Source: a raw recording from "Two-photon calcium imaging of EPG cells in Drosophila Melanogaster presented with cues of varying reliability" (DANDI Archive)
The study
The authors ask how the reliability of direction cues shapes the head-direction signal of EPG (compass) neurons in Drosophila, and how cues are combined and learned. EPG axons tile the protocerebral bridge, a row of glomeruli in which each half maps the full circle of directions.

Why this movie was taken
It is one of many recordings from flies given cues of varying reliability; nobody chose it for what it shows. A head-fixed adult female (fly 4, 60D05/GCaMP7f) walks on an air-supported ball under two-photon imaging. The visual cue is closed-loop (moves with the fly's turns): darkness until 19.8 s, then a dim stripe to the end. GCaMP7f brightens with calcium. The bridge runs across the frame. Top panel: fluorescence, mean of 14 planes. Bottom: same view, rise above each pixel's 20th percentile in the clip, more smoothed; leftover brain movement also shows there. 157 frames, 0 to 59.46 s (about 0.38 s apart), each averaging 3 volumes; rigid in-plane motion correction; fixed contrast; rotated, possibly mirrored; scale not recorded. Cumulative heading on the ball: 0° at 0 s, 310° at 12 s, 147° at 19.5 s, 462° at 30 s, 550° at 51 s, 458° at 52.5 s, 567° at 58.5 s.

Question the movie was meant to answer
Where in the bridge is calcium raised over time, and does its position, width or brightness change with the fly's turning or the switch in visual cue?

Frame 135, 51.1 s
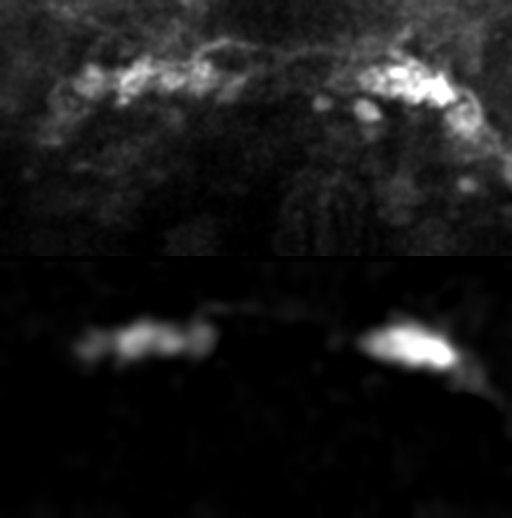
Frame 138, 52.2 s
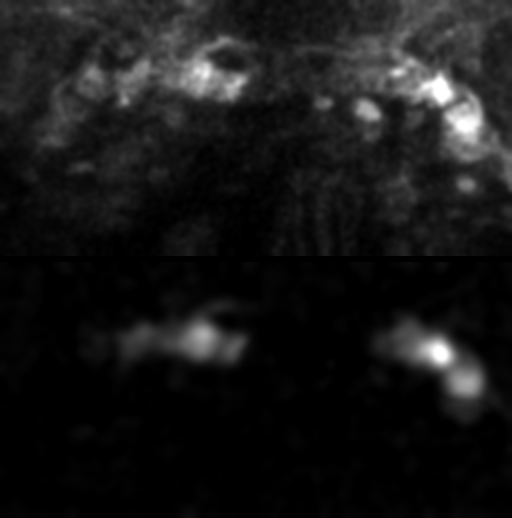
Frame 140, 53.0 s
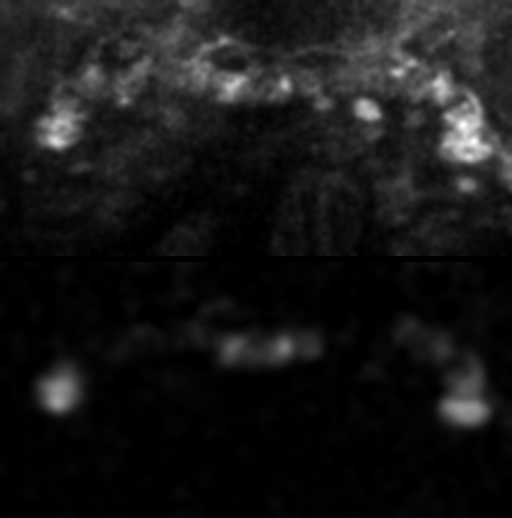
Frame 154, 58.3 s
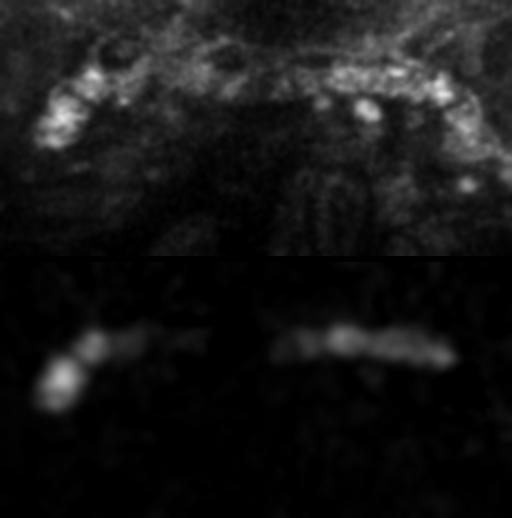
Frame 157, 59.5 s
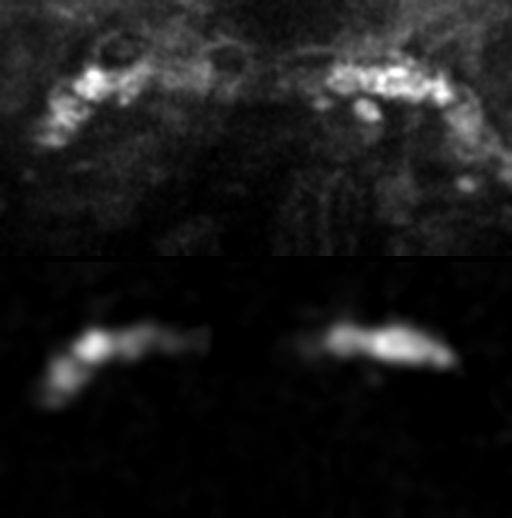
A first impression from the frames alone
A second flattening ends with the bump at a new offset to heading while the stripe is on. Seen: the bump waits at both tips and the midline (56.0 s), weak signal spans the whole bridge (57.6 s), and a strong new peak grows at the bend of one half and the middle-to-outer axons of the other (59.5 s). This repeats the 22.9 to 25.2 s sequence. From the given headings, it is 207 degrees within the circle at 58.5 s, near the 190 degrees at 51 s, yet the bump is in a clearly different place. Inference: a flattened state may be when the compass can be reassigned to another offset, so low amplitude would precede a re-anchoring or an error rather than merely accompany turning.

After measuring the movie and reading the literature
Compass signal flattens as it slips off heading
In one walking fly the brain's direction signal spread over its whole map four times in a minute, and each time its alignment with the fly's heading changed, but the alignment also changed without spreading, and one change reversed within seconds.

EPG neurons carry one activity peak around a ring, seen in the bridge as two matching peaks. I read their position along the bridge and compared it with the fly's turning.

What could not be settled comes first. Whether flattening precedes and permits the offset change is untested: heading is known every 1.5 s and the clip ends two seconds after the event. My favoured mechanism, smear of a moving bump, failed as a complete account.

The observation is real. At 56.4-57.6 s the peaks spread over the bridge, ring modulation falls to 0.33 of its median, and a peak regrows at the left bend and right middle. Tissue was steady and total bridge signal unchanged. The offset went from -108° to +63°, already falling to about +40°. Relative to 51 s, the reader's reference, the bump moved 78°, then 53°.

The interpretation is partly supported. Offset changes exceeded turn-matched compact periods in 4 of 4 dips in this movie, none of about 137 circular shifts matching their mean. Over six movies it is 14 of 20, or 9 of 10 for the deepest dips, but 0 of 2 in one fly, and at that threshold the other five movies are not significant individually. The claim should stay with this fly, as an association.

Re-anchoring is not supported. After the 23 s dip the offset was back near its earlier value within a few seconds. Slips beyond 90° without a deep dip occurred in 11 episodes in 5 of 6 movies, so flattening is not needed.

Projection and averaging could contribute: frames average 14 planes and three volumes, and calcium decays slowly. Removing a 0.6 s decay restores the frames at 56.8 and 57.6 s, but not that at 57.2 s, nor one at 22.9 s, although a synthetic moving bump is recovered. Blur from the measured heading predicts far too shallow a dip (0.60-0.94). Smear would need the bump to outrun the fly, which is itself a slip. A hidden fast turn remains possible.

I therefore favour a loosely tracking compass that slips, with flattening accompanying many large slips and smear as a partial cause. The source paper reports fly-to-fly differences in accuracy with this dim stripe, links wide bumps to low accuracy and easier remapping, and discards poorly fitted time points. In mice, low gain already goes with faster and larger resets. What is left is a fly example on a scale of seconds, without a cue shift, needing full recordings with 50 Hz heading.

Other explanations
1. A weak-bump state that enables a new offset, about 0.18. For: 4 of 4 dips in this fly; 9 of 10 deepest dips over all movies; a residual flat frame that decay removal does not restore. Against: threshold dependent (14 of 20 at 0.5; 14 of 21 at 0.6), 0 of 2 in rec_15982117, reversal after 23 s, 11 compact slips, order untested.
2. A fast turn unseen between 1.5 s heading samples, about 0.15. For: bump goes out about 180° and ends near its start within 1.5 s. Against: samples 540, 587, 567 would have to hide it, and it does not explain a +40 to +63° end offset.
3. Decoding noise at low amplitude, about 0.04 for the end state here (both halves agree) but a serious concern for the route at 56.4-57.6 s and for rec_15981921, where halves differ by 31° in flat frames.
4. Brain motion, focus or display, about 0.03. Depth movement hidden by the 14-plane mean was not directly tested.

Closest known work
Nearest: PMC10060160 (Ajabi et al., opened). Mouse head-direction cells: lower network gain goes with faster and larger-range resets; gain falls and drift grows in darkness. Same: weak bump linked to offset change. Differs: mouse thalamus, imposed cue shifts, gain is total activity, and resets rotate continuously; here total bridge signal is not reduced and no cue was shifted.
PMC12321575 (source, opened): wide bumps go with low accuracy and easier remapping, over flies and blocks.
PMC5440168 (opened): E-PG drift in darkness, bump amplitude varies with angular velocity, low population-vector turns excluded.
PMC12724720 (opened): offset highly variable in darkness, a few flies remap, phase disagreement between two cell types at low amplitude put down to noise.
PMC13450861 (opened): model where uncertainty appears mainly as bump movement with a near-constant instantaneous profile.
Left as new: only the seconds-scale, uncued association in a fly, mainly one fly.

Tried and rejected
Motion, duplicates and saturation. Three ring lengths, PCA and lags 0-1.2 s leave the main movie's tracking (R) unchanged. Opposite bump-heading sign: R=0.04. Overlapping sliding windows (130° against 35°) replaced by events. My first event test (13 of 19, 43° against 34°; main p=0.03 from 3 events) left out the 57.2 s event itself because of the clip end; a check includes it with a shortened after-window. Low R is not enough to predict the effect: rec_15981903 (R=0.25) has one dip with a 30° change, and rec_15981921 has R=0.19. Several thresholds were tried with no correction for multiple tests.

